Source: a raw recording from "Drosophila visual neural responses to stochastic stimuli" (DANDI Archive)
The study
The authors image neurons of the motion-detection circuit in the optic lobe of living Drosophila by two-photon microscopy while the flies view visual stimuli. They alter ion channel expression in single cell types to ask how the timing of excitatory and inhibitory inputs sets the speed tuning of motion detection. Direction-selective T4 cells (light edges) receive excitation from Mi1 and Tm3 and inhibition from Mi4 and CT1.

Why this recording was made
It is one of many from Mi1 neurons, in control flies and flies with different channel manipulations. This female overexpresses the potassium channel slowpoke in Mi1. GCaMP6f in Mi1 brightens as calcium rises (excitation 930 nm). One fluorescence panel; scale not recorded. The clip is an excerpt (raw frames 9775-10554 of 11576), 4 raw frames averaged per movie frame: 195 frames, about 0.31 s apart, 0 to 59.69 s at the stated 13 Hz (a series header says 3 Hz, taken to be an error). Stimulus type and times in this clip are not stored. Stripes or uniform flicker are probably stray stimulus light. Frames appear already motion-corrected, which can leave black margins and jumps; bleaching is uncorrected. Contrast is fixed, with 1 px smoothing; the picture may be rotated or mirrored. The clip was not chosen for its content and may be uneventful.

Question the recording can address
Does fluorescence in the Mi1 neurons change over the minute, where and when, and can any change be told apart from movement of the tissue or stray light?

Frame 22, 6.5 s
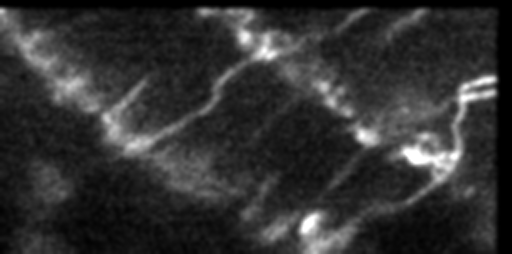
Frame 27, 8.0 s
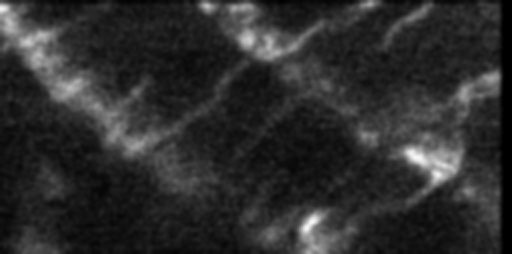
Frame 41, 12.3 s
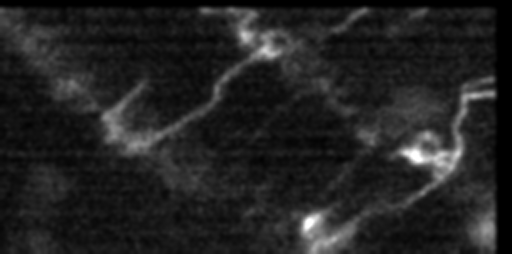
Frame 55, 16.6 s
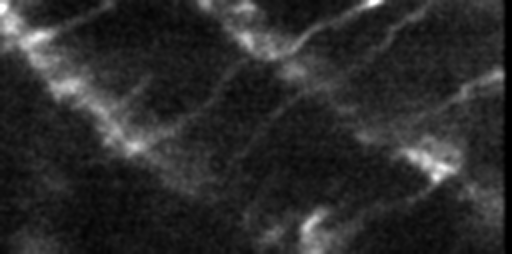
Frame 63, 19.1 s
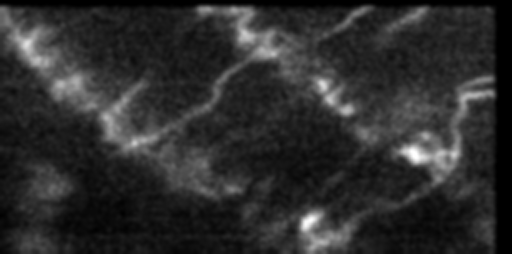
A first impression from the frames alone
Mi1 calcium is raised throughout each flicker epoch although mean stray light hardly changes. Seen: the outer lower band brightens each of the six times the stripes vanish (near 5, 15, 25, 35, 45 and 55 s) and dims at the five returns, in relaxed and displaced tissue alike. The linking neurite does not follow. Average stray light barely changes at the switches, but it varies more from frame to frame without stripes. Inference: the screen alternates between steady light and flicker of similar mean, so Mi1 calcium reports flicker contrast. A linear ON cell should keep roughly the same mean calcium. A raised mean implies rectification, by calcium entry, GCaMP nonlinearity or slow summation. Slowpoke opens with depolarisation and calcium, so it could change this rectification as well as the kinetics.

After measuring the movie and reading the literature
Mi1 calcium rises during flicker of similar brightness
About every ten seconds, when the screen appears to go from steady grey to flicker of similar average brightness, calcium rises in many parts of these fly visual neurons and stays up for about five seconds; a control fly shows this in fewer places, and some places there do the opposite.

No stimulus log, column-by-column light measure or voltage recording exists here, so cause and mechanism are inferred. What is seen is clear. Mi1 neurons bring the ON signal to T4 motion detectors, and in this slowpoke fly 83 of 100 bright arbor blocks are higher in all five testable stripe-free epochs and none is lower in all five; wrong-period cycles give 1.8% on average, 13% at most. In the outer lower band the level is 2.2 to 2.6 times that of neighbouring striped epochs, alike in both tissue poses. The linking neurite is flat in four of five epochs but is fading, and another neurite follows strongly, so 'neurites do not follow' is too broad.

In this fly mean stray light far from the arbors is the same (251.1 v 251.3) while its spread doubles, though single epochs differ by up to 22 either way. At the grey light level all 100 blocks stay above their own grey value. The simplest inference is steady grey alternating with flicker, and Mi1 calcium with a net rectifying response. Lamina input, calcium entry and GCaMP6f nonlinearity cannot be separated.

The rise recurs in five of five other flies, but unevenly: 56/63 and 42/79 blocks (slowpoke), 59/64 (eag-DN), 31/74 (control), 51/80 (NaChBac). Several results speak against a rule for all Mi1 columns. In the control the average rise is small (-0.02 to +0.22) and nearly vanishes at equal light (0.90 v 0.84). Flicker is slightly brighter in four of the other flies (3.5-5%), in every tested epoch in NaChBac. Correcting for motion and image match leaves only +0.07 in NaChBac and +0.16 in the control's best blocks, although this over-corrects. In the control 14 of 74 blocks, and in one slowpoke fly 13 of 79, fall in all five epochs; suppression and focus change are both possible.

Since flies without slowpoke also rise, slowpoke is not needed; whether it changes the size cannot be judged from three slowpoke flies and one control. Frame averaging, gamma and clipping cannot make a region-specific ten-second cycle.

The source paper could not be opened. The nearest paper read shows sustained Mi1 calcium to full-field light; another explains why calcium imaging misses decrements. What is left as new is a raised mean during flicker at similar mean light, largely expected. It is a useful warning that a grey baseline and a noise-epoch mean are not interchangeable.

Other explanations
1. Higher mean light in flicker. Main fly against: 251.1 v 251.3 far from arbors; 100/100 blocks above grey at grey light. For, in others: far light is 3.5-5% higher in slowpoke-2, eagDN, control, NaChBac; scatter-corrected differences run from -5.4 (SE 1.7, eagDN) to +4.1 (SE 3.5, NaChBac). Light per column unknown. Probability 0.1.
2. Tissue motion or focus. Against: both poses, six flies. For: regressing on shifts and local match shrinks the top-block effect to +0.48 (main), 0.26, 0.29, 0.67, 0.16 (control), 0.07 (NaChBac), and to about zero in the weakest main blocks (0.02). Match itself rises with signal, so this over-corrects, but motion is not fully excluded in NaChBac and control. Probability 0.05 for the main fly.
3. Laser, gain, display or projection artefact: see averaging below. Against: nil to +1.6 in the same frames and opposite signs in two movies. Probability 0.02.
4. Linear slow summation alone cannot raise the mean at equal mean input. Probability 0.05.
5. GCaMP6f nonlinearity rather than rectified calcium: not excluded; a form of net rectification.
Processing: averaging 4 raw frames smooths but cannot make a 10 s rise; gamma and contrast were undone; about 0.03% of pixels saturate and about 3% are at the floor, the latter including margins. The excerpt is 60 s, so later adaptation is unseen. Prior motion correction could add small errors.

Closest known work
Nearest opened: PMC13211874. Same cell and GCaMP6f; full-field ON flashes give a transient and a sustained plateau that returns to baseline at OFF, and ternary noise is used for receptive fields. Flashes change mean light; no noise-v-grey mean is given in the passages read. Left as new here: only the raised mean in flicker at similar mean light.
PMC8371135 (opened): calcium imaging shows decrements poorly unless baseline is raised, and T5 has a rectifying voltage-to-calcium step; other cells, same principle.
PMC8891015 (opened): Mi1 voltage correlates positively with luminance in white noise; voltage, not mean calcium.
PMC8967382 (opened): says Mi1 adapts to contrast strongly and almost at once, citing Matulis 2020. The id tried for Matulis (from memory) did not open.
Leads from memory only: Behnia 2014 (id tried did not open) and Yang 2016.

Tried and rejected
First registration call failed for a software reason; replaced by own cross-correlation. Lag correlation of F with background is not proof of ON polarity, because background holds scattered fluorescence; a check repeats the light test with pixels far from arbors. Onset and offset time constants (0.09-0.71 s and 0.24-1.18 s) show no order by genotype and are too coarse to compare. Slowpoke as cause rejected, since the other genotypes also rise. Regression on local match over-corrects but is reported. My first claim that stray light is equal in all six flies is withdrawn.

